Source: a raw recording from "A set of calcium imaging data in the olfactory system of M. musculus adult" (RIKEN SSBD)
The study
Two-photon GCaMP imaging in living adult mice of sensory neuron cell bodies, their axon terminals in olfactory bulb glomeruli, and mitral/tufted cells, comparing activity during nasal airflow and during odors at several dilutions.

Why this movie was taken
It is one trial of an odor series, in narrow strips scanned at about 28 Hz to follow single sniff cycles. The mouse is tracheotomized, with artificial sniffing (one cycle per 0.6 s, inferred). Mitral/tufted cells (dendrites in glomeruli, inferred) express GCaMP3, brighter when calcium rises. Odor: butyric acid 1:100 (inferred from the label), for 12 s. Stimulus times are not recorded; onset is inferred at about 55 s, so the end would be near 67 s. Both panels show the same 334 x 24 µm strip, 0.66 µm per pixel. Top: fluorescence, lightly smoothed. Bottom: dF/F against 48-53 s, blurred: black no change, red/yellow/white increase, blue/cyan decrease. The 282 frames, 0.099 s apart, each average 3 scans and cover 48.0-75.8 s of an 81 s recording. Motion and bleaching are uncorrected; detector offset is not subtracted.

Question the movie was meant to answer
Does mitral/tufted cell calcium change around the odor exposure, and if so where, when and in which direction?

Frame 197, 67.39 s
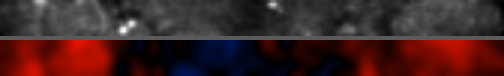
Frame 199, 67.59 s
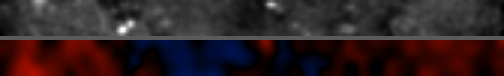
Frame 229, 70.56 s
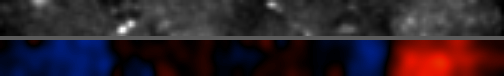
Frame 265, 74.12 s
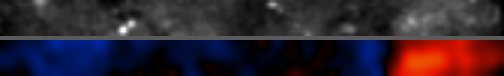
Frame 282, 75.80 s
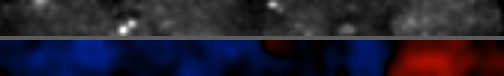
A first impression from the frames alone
After odor, one glomerulus alone resumes sniff-locked activity that grows over about 3 s and then plateaus. Seen: after returning near baseline at 67.8-68.6 s, this tuft pulses once per sniff. Peaks grow from about 6% to about 41% by 71.8 s, then hold at 32-44%, while troughs also climb. No other tuft does this. Pre-odor pulses in the same tuft reached only 11-14%. Inference: a response that grows after odor is not simple washout. Candidates are airflow drive meeting relief of presynaptic or periglomerular inhibition, recovery of adapted sensory neurons past their earlier gain, a slow sensitization of external tufted cells, or residual odor that is most effective at low concentration once desensitization or antagonism lifts. The last would also be notable, as a glomerulus that prefers the tail of the plume.

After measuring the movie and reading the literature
One glomerulus re-awakens after the odor ends
In 4 of 4 trials from one imaged field, one of three glomerular regions excited by butyric acid starts pulsing with each artificial sniff again within about two seconds of the odor's end and strengthens to three to four times its pre-odor pulsing, while the other two stay below their pre-odor level; the cause is untested.

Not tested, and needed to name a cause: air-only trials, an odor-plume trace, lower dilutions, sensory-axon imaging and other mice. What follows is one glomerulus in one field.

Dendrites of mitral and tufted cells in three regions respond strongly to 12 s of butyric acid. When the odor ends they fall together. The region at the right end then starts again. In movie 17 its sniff peaks climb from 15% to about 100% between 68.3 and 71.8 s, and its troughs rise too. The first reader's description is correct.

It repeats in 4 of 4 trials. Pulse amplitude reaches 36-41%, against 9-11% before odor, and the mean rises to +64 to +82%. Growth of the mean is clear in all four; growth of pulse size is weaker in trials 20 and 19, where pulses are already enlarged in the first window. In trial 20 the odor and the re-awakening were both about 0.8 s late, so the event follows the odor. Image shifts are at most 0.5 um, the strip is a single plane, and three-scan averaging cannot lift the mean, so processing is an unlikely source.

Neighbours behave differently, with qualifications. The left tuft stays 17-27% below baseline and loses most of its pulsing. T3 stays 19-30% below baseline but keeps a weak pulse, perhaps light scattered from its bright neighbour. The middle region, barely excited by odor, starts with small pulses after odor and recovers in three of four trials, never above its earlier mean. Regrowth as such is therefore not exclusive to the right tuft; overshoot is.

The cause is inferred. Residual butyric acid acting on a sensitive glomerulus recovering from adaptation is the simplest account, since this tuft leads and responds most. That evidence is modest: the lead is shorter than a frame and T3's peak nearly equals it in two trials. Against it, the tuft falls as early as the others and T3, equally adapted, does not rebound. Airflow drive released from inhibition is the main rival, and the middle region's recovery fits it. Sniff phase after odor lies between the pre-odor and odor phases, so it does not decide.

A decaying odor at fixed gain cannot make a response grow from baseline, so the reader's 'not simple washout' holds in that narrow sense. Washout with recovering gain is not excluded.

The source paper could not be read. The nearest paper opened reports post-odor glomeruli traced to flow changes (PMC6768483); rare OFF glomeruli are also known (PMC3578271). An 'afterimage' paper that might contain this could not be opened. It is best filed as a new case of a known kind.

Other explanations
1. Airflow drive to R amplified by altered presynaptic, periglomerular or lateral inhibition (about 30%). For: R pulsed with air beforehand; L and T3 shift the other way; the middle region's airflow pulses also start low and recover after odor in 3 of 4, as if airflow drive is suppressed everywhere and then released, with R overshooting; phase moved part way back to pre-odor. Against: needs a glomerulus-specific rule; inhibition untested.
2. After-effect inside sensory neurons: sensitised airflow response, or release from receptor or spike block (about 10%). For: strong odor, undershoot first. Against: receptor-specific; no axon recording.
3. Flow or pressure change at the odor valve acting on a mechanosensitive glomerulus (about 10%). For: reported in lateral bulb (PMC6768483). Against: growth takes seconds, and middle-region pulses never exceed their pre-odor mean.
4. Second scheduled stimulus (about 3%): no stimulus record; timing follows odor offset in trial 20.
5. Motion, focus, bleaching, processing (under 2%). The strip is a single plane, not a projection. Averaging 3 scans leaves about 6 frames per sniff, which can make single peaks wobble but cannot raise the 1.2 s mean. Post-odor rise does not depend on the 48-53 s baseline. The 75.8 s cut hides the decay, so duration is unknown.

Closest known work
Nearest opened: PMC6768483 (passages read). Sensory-axon imaging; some ventral lateral-bulb glomeruli respond after odor removal, traced to vacuum onset and pressure, mainly at low odor concentration. Same: post-odor activation of a subset of glomeruli, airflow involved. Differs: locked to valve flow, not seen at the higher concentration or in the dorsal bulb. Left as new: a strongly ON glomerulus that falls below baseline, then regrows sniff by sniff over seconds, beside suppressed co-activated regions.
PMC3578271 (passages read): OFF responses in 3% of responding juxtaglomerular cells and 2% of glomerular regions; transient OFF type, not an ON glomerulus regrowing.
PMC6397952 (passages read): mitral/tufted cells selective for concentration decrements; sniff-to-sniff contrast, not slow growth.
PMC8059884 (passages read): slow return, or facilitating glutamate input during odor; no regrowth after baseline in the passages read.
PMC4585128 (passages read): habituation recovering over minutes, peripheral.
PMC3027679 (passages read): airflow patterns mitral/tufted cells; no after-effect in the passages read.
PMC7335155 (searched): no post-odor effect found.
PMC3761593 (Patterson 2013, odor 'afterimage'): not in the open collection; known only by title, cited in checks. It may already contain this.

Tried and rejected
'Neighbours fall silent': withdrawn. L nearly does; T3 keeps a weak pulse in 4 of 4, possibly scatter from R.
'No other region regrows': narrowed. The middle region regrows modestly in 3 of 4, without overshoot.
A jointly fitted sniff frequency (1.650 Hz) made post-odor pulses look like odor phase; it was biased by the phase shift. With 1.666 Hz (fitted to L in odor) and within-window comparison the phase is intermediate.
Two tufts inside R: rejected; all sub-strips rise.
Exponential rise fits gave tau 1.7-3.3 s in three trials but 11 s in trial 16; not relied on.
Checks failed and give no usable results.

